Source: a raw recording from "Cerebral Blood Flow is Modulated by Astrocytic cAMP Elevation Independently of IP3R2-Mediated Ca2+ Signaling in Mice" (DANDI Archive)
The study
The authors ask whether a rise in astrocyte cAMP changes the diameter of brain blood vessels in mice, and whether that needs calcium release through the IP3 receptor type 2. The blue-light-driven cAMP enzyme bPAC is expressed in cortical astrocytes; control mice, IP3R2 knockouts, startle and whisker stimulation serve as comparisons.

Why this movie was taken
It is one of many raw recordings and belongs to the control group for the bPAC mice; what the controls express besides the indicator is not stated. Female C57BL/6j mouse, 11 weeks, ketamine-xylazine anaesthesia; somatosensory cortex seen from above with a one-photon macroscope. Left: fluorescence of a red astrocytic calcium indicator (brighter when calcium rises); vessels are dark and single cells are not resolved. Right: smoothed change from the first 14 s (mid-grey none, white brighter, black dimmer; -20% to +20%). A 25 ms blue-light pulse is expected at about 14 s, but is neither stored nor clearly visible in this file. The clip runs 0 to 89.4 s, 150 frames about 0.6 s apart, each averaging three raw frames, cut from a longer recording. Blood volume, movement and bleaching also change brightness; neither motion nor bleaching was corrected. Spatial scale not recorded; the view may be rotated or mirrored.

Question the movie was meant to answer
In a control mouse, does the astrocyte calcium signal or the appearance of the vessels change after a brief blue-light pulse, and if so when and where?

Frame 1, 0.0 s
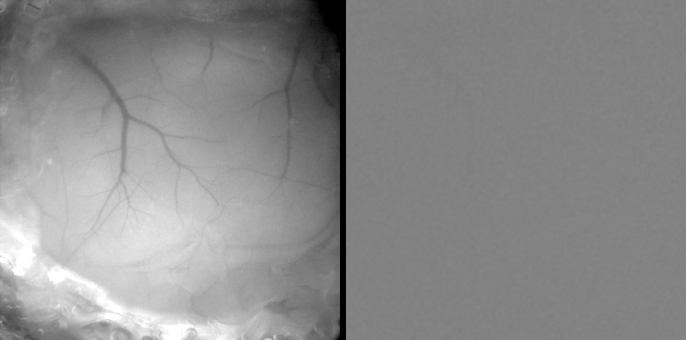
The cortical astrocytes here tile the tissue beneath a branching network of pial vessels, and their endfeet wrap the vessels that dive into the cortex. The indicator brightens when calcium rises in their cytosol, so each patch of glow pools many astrocytes and their fine processes. Haemoglobin absorbs light, so the blood-filled vessels stand out as dark trees that taper into fine branches; this view alone does not securely separate arteries from veins.

In other work, noradrenaline and other transmitters acting on Gq-coupled receptors raise astrocyte calcium, largely by IP3R2-mediated release from the endoplasmic reticulum, while arterial smooth muscle and capillary pericytes set vessel diameter. The wider study asks whether astrocyte cAMP can drive either response. This control tests what the blue pulse, expected near 14 s, does without the bPAC manipulation, through light or heating alone or by coinciding with spontaneous activity.

For now the astrocytes are at rest, under ketamine-xylazine, which probably damps arousal-driven noradrenaline release. Their signal sits almost uniformly at the reference level, with no focal calcium rise and no vessel pattern clearly emerging in the change map. Because this frame is part of that reference period, the flatness sets a starting point and says nothing yet about stability.

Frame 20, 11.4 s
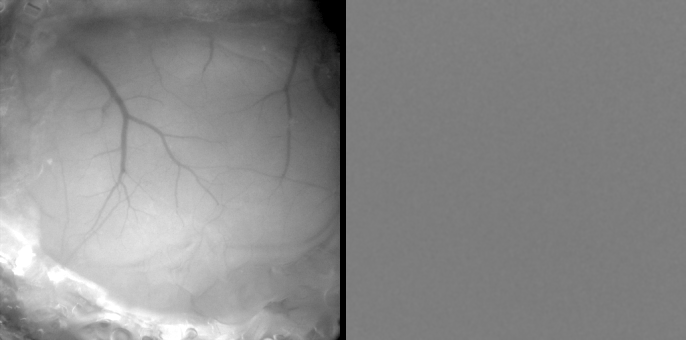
The astrocytes stay at rest through the last seconds before the expected pulse. No patch brightens, no wave crosses the cortex, and the pial vessels keep the same branching and apparent calibre. Their outlines are not visible in the change map, which argues against any sizeable dilation, constriction or tissue shift, though small changes in diameter would be missed at this resolution.

The only trend is a very slight dimming, a little over half a percent in 11 s, or roughly 3 percent per minute. It is already uneven: the central cortex fades fastest, and the tissue toward some margins, above all the dark upper one, fades much less. Bleaching in the most strongly expressing or most brightly lit tissue would look like this, although a slow drop in resting calcium or a small rise in blood volume could contribute. These seconds still belong to the reference period, so the baseline is quiet but drifting before any light is expected, and later dimming has to be judged against that slope.

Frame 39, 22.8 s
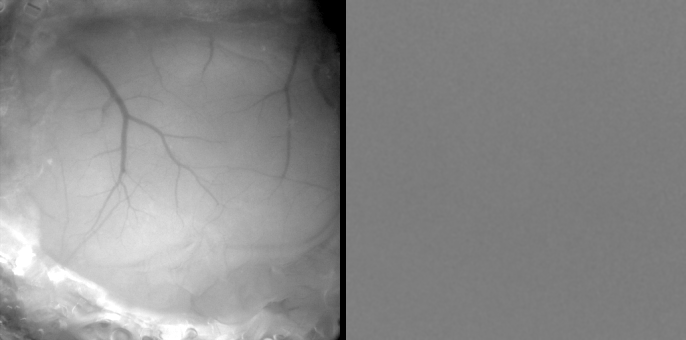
The astrocytes show no population calcium response in the roughly nine seconds after the expected pulse. No wave spreads, and the cortex stays within about one percent of reference. A bPAC mouse from the same study, imaged the same way, begins to brighten two to three seconds after the expected pulse and gains about 30 percent, so a response of that kind would have been obvious. The one focal change is a point-like spot beside the upper part of the second large vessel tree. It starts to brighten around 11 to 13 s, before the pulse is expected, and gains well under one percent. It may be a single cell or a speck.

The pial vessels keep their apparent calibre. In other work, sufficient blue light dilates arterioles without any opsin (PMC5290324), and it can directly photoactivate some red indicators such as R-GECO1 (PMC3586699); neither effect is evident here.

The cortex keeps fading at about the rate it had before the pulse. The signal also jitters by a few tenths of a percent from frame to frame, together in the cortex and at the margins, which points to illumination rather than astrocytes.

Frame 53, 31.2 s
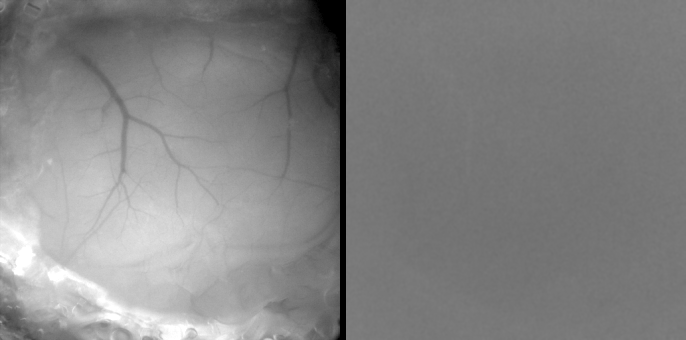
The cortex dims somewhat faster toward the end of this interval, with no sign of a spreading astrocyte calcium rise. The signal is near reference at 27 s, then falls to roughly two percent below it by 31 s, slightly more than the slow fade alone would give. The fall is deepest over the central and lower exposed cortex and weaker toward the margins, so illumination alone does not explain it. A small rise in microvascular blood volume, absorbing more light, is a plausible cause; a modest drop in resting astrocyte calcium would look similar.

The trunk of the large branching pial vessel shows as a very faint bright line in the change map near 25 s, is lost by 27 to 28 s, and returns from about 29 to 31 s as the tissue dims. The vessel may have narrowed slightly, lost some blood, or simply dimmed less than the tissue around it. Its calibre looks unchanged in the fluorescence view and its position is stable, so neither constriction nor a sideways tissue shift is established. More than ten seconds after the expected pulse and riding on an older drift, these changes could equally be spontaneous.

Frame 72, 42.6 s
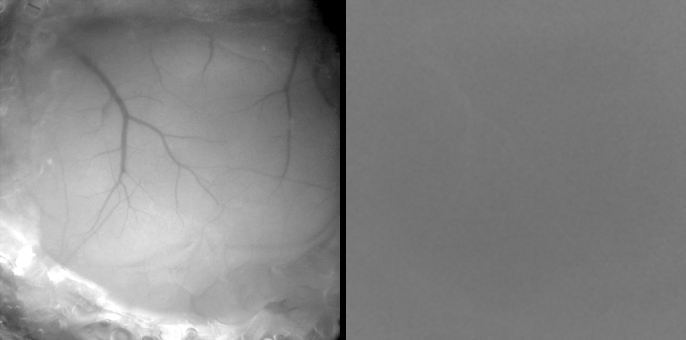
The cortex recovers only slightly and then dims further, still with no spreading astrocyte calcium rise. The signal climbs from nearly two percent below reference to about one percent below by 34 s, then sinks to roughly two percent below around 41 s, again deepest over the central and lower cortex. It does not return to baseline: the swing rides on the slow fade that began before the pulse. The small bright spot beside the second vessel tree is fading.

The trunk and a main branch of the large pial vessel almost vanish from the change map near 33 to 35 s and return with the dimming, clearest near 41 s and fainter by 42.6 s. The second tree and a short neighbouring vessel pale with it, only more faintly.

This joint rise and fall over several vessels suggests a reversible, probably haemodynamic fluctuation: more blood in the tissue would absorb more light, while the vessels, already dark, dim less. Dips near 31 and 41 s loosely fit the roughly 0.1 Hz vasomotion known from other work (PMC12096159), though a small calcium decline remains possible. Calibre looks unchanged, and nothing ties these swings to the pulse.

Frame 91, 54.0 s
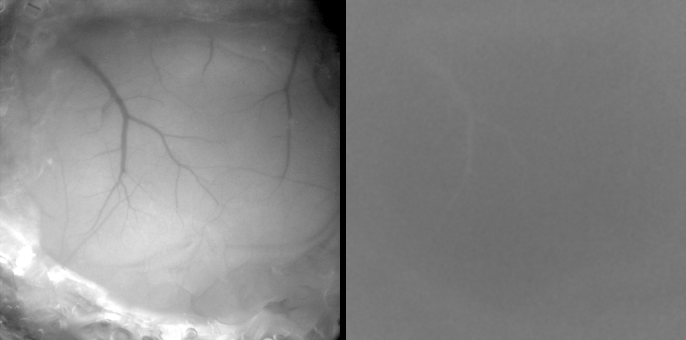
The cortex sinks further through two small dips, again without any spreading astrocyte calcium rise. The signal is about 1.6 percent below reference at 44 s, falls to two and a half percent by 50 s, eases slightly at 52 s and is back near two and a half percent at 54 s, deepest over the central and lower cortex. The recoveries are partial, so the slow decline dominates.

With each dip, the large pial vessel emerges in the change map, most completely at 54 s, when the trunk, the side branch and a distal branch are all traceable. Branches running in different directions pale together without obvious dark edges, which again argues against a sideways shift. The second tree pales at the same times but more weakly, as its shallower shadow would predict. Less dimming over blood than over tissue therefore fits both trees; slight narrowing or blood loss remains possible, although calibre looks unchanged.

The last two dips come only about four seconds apart, faster than a regular 0.1 Hz rhythm. The fluctuation is probably haemodynamic but irregular, and nothing ties it to the pulse.

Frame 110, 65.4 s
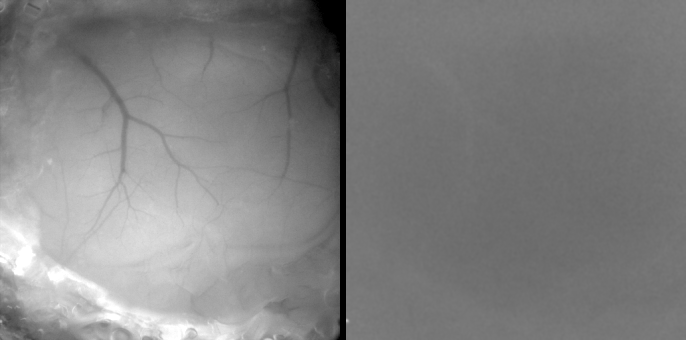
The astrocytes still show no focal or spreading calcium rise some 50 s after the expected pulse, while the cortex stays dim. It recovers only partly near 57.6 s, dips again by 61.8 s, eases near 63.6 s and is roughly three percent below reference at 65.4 s, deepest over the central and lower cortex.

The large pial vessel swings with the tissue. Its pale trace nearly disappears at 58 to 59 s, returns at 60 s, is clearest with its branches at 61.8 s when the cortex is darkest, softens near 64 s as the cortex lightens, and is recovering as a faint trunk by 65.4 s. The second tree and the short neighbouring vessel pale with it at 60 to 62 s. This coupling suggests one shared, reversible change over several seconds, probably more blood in the tissue while the larger vessels dim less, laid over a slow fade from bleaching, tissue blood or lower resting calcium. Its smooth rise and fall over many frames fits slow vascular fluctuation better than heartbeat or breathing, although sampling this slow cannot exclude an aliased rhythm. The vessel's apparent calibre is unchanged.

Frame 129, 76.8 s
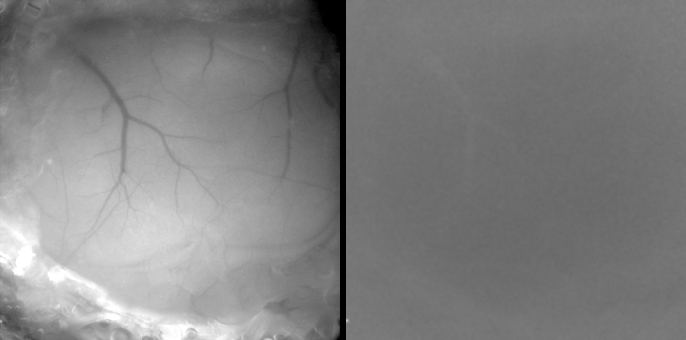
The astrocytes remain quiet about a minute after the expected pulse, with no spreading calcium rise. The cortex has nearly levelled off, roughly three percent below reference and still deepest over its central and lower parts. The absence of a clear return to baseline favours a slow process, such as bleaching or a lasting change in tissue blood, over a calcium transient. From about 74 s a single point-like spot between the lower branches of the large pial vessel brightens by about half a percent. It is far too small for a population response and may be one cell or a speck.

The large pial vessel keeps changing on top of this level. Its trunk and side branch are traceable at 67.2 s, soften through 69 to 73 s, sharpen at 75.0 s together with a lower branch, and fade to mainly a faint trunk by 76.8 s. The surrounding cortex makes small matching swings, darkest relative to the margins at 67 and 75 s, so tissue and vessel still share a cause, most plausibly blood content. Slight changes in calibre or focus cannot be excluded. The irregular timing suggests spontaneous fluctuation rather than a delayed light response.

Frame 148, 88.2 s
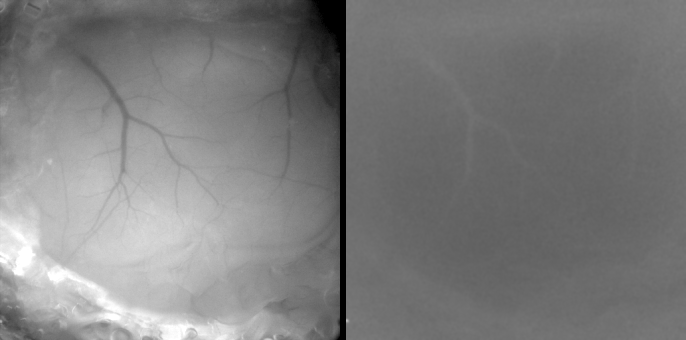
The astrocytes end the clip quiet, with no spreading calcium rise more than 70 s after the expected pulse. The cortex nevertheless dims further, to roughly four percent below reference over its centre by 88.2 s, so the levelling I described was not final. Bleaching, more tissue blood or lower resting calcium could each underlie this slow decline. The point-like spot between the lower branches of the large vessel peaks near 82 s, under one percent, and begins to fade.

The large pial vessel and its branches pale at 78.6 to 81.6 s, soften near 83 to 84 s without vanishing, then return and are clear at 86.4 and 88.2 s, when the cortex is darkest. The short neighbouring vessel and the second tree pale with it, readable at 81.6 s and again at 88.2 s, as they have more faintly in earlier swings. Vessels of different size and direction paling together with tissue dimming suggests a shared cause: most simply less dimming over blood than over tissue, with a common haemodynamic fluctuation on top; a slight focus change remains possible. Their apparent calibre is unchanged, so this control shows no clear pulse-linked calcium or vascular response.

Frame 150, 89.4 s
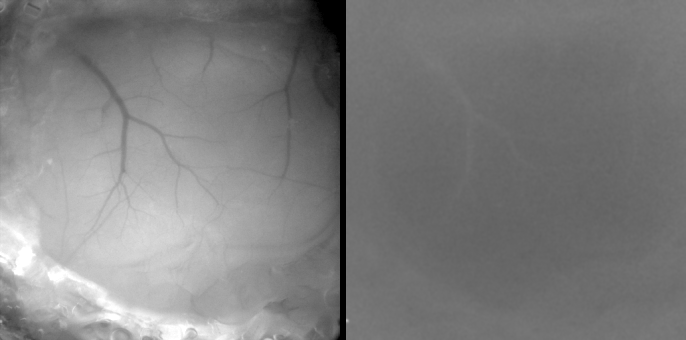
The astrocytes stay quiet in the last second, with no spreading calcium rise, and the cortex remains about four percent below reference over its central and lower parts.

The large pial vessel's pale trace softens slightly by 89.4 s and the short neighbouring vessel fades, while the surrounding tissue barely changes. This is the falling edge of a swing that has been building since about 84 s, not an isolated flicker. Across the clip such swings last several seconds and recur irregularly, often six to ten seconds apart, in both vessel trees and in step with the tissue. That tempo is close to the slow vasomotion of other work (PMC12096159), though aliased breathing cannot be excluded.

Over the whole clip, this control shows no clear calcium or calibre response tied to the expected pulse. It shows a slow dimming that began before the pulse and kept about the same slope through it, and vessels that lose only about 70 percent as much signal as the tissue beside them and so slowly turn pale. The large vessel's trunk appears at most about two percent narrower at the end, a gradual drift without a step. Bleaching, tissue blood volume and resting calcium cannot be separated here, and small diameter changes or single-cell calcium events could have been missed.

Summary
Cortical astrocytes tile the tissue and wrap its penetrating vessels with endfeet. In other work, Gq-coupled receptors raise their calcium largely through IP3R2, while smooth muscle and pericytes set vessel calibre. Here the pooled indicator signal reports many astrocytes together, and absorption by blood makes the pial vessels dark.

The astrocytes were quiet before and after the expected pulse, with no spreading calcium rise. The cortex faded slowly from the first seconds, at about 3 percent per minute both before 14 s and through 31 s, and ended about four percent below reference over its centre. Small swings rode on this fade, with dips near 31, 41, 50, 54 and 62 s and only partial recoveries. Two point-like spots brightened by under one percent, one starting around 11 to 13 s and one around 74 s.

The pial vessels dimmed less than the tissue, so both large trees gradually paled in the change map, the larger one most visibly. Their paling rose and fell over several seconds together with the tissue. Apparent calibre changed by no more than about two percent. Bleaching probably supplies much of the slow fade and blood volume the swings, but neither is proved.

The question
Partly answered. The pooled astrocyte signal shows no rise after the expected pulse: the cortex stays within about one percent of reference to 22.8 s and keeps its pre-pulse slope. Three other anaesthetized control recordings, one from the same mouse, also only fade, by roughly 3 to 7 percent, whereas a bPAC mouse brightened by about 30 percent, beginning two to three seconds after the expected pulse. The vessels show no step in calibre at the pulse, and a 5 percent change in the main trunk would have been measurable. They do pale in the change map, faintly from about 25 s and clearly by 41, 54 and 88 s, but this follows a drift that began before the light. The movie cannot confirm that the pulse was delivered, exclude small diameter changes or single-cell events, or separate calcium from blood and bleaching.

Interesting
1. The exposed cortex dims more than most of its margins, and this pattern begins to form before the pulse. It could reflect bleaching of strongly expressing tissue, increasing microvascular blood or falling resting calcium. I am confident of the pattern and timing, not the cause. Imaging a calcium-insensitive red fluorophore together with haemoglobin reflectance, and varying excitation power, would separate these.

2. Both pial trees pale in step with each other and with tissue dimming, often six to ten seconds apart. Slow vasomotion filling the tissue with blood is my best guess; aliased breathing or focus could mimic it. I am confident of the coupling and unsure of the source. Faster imaging with breathing recorded, and plasma-labelled diameter by two-photon imaging, would test this.

3. The astrocytes produce no visible spontaneous calcium wave in 89 s. Anaesthesia probably lowers noradrenergic drive, but synchronous events may simply be rare, or indicator sensitivity poor. I am confident about the absence at this scale only. Repeating the recording in the same mouse awake, with startle as a positive control and an adrenergic blocker, would distinguish these.

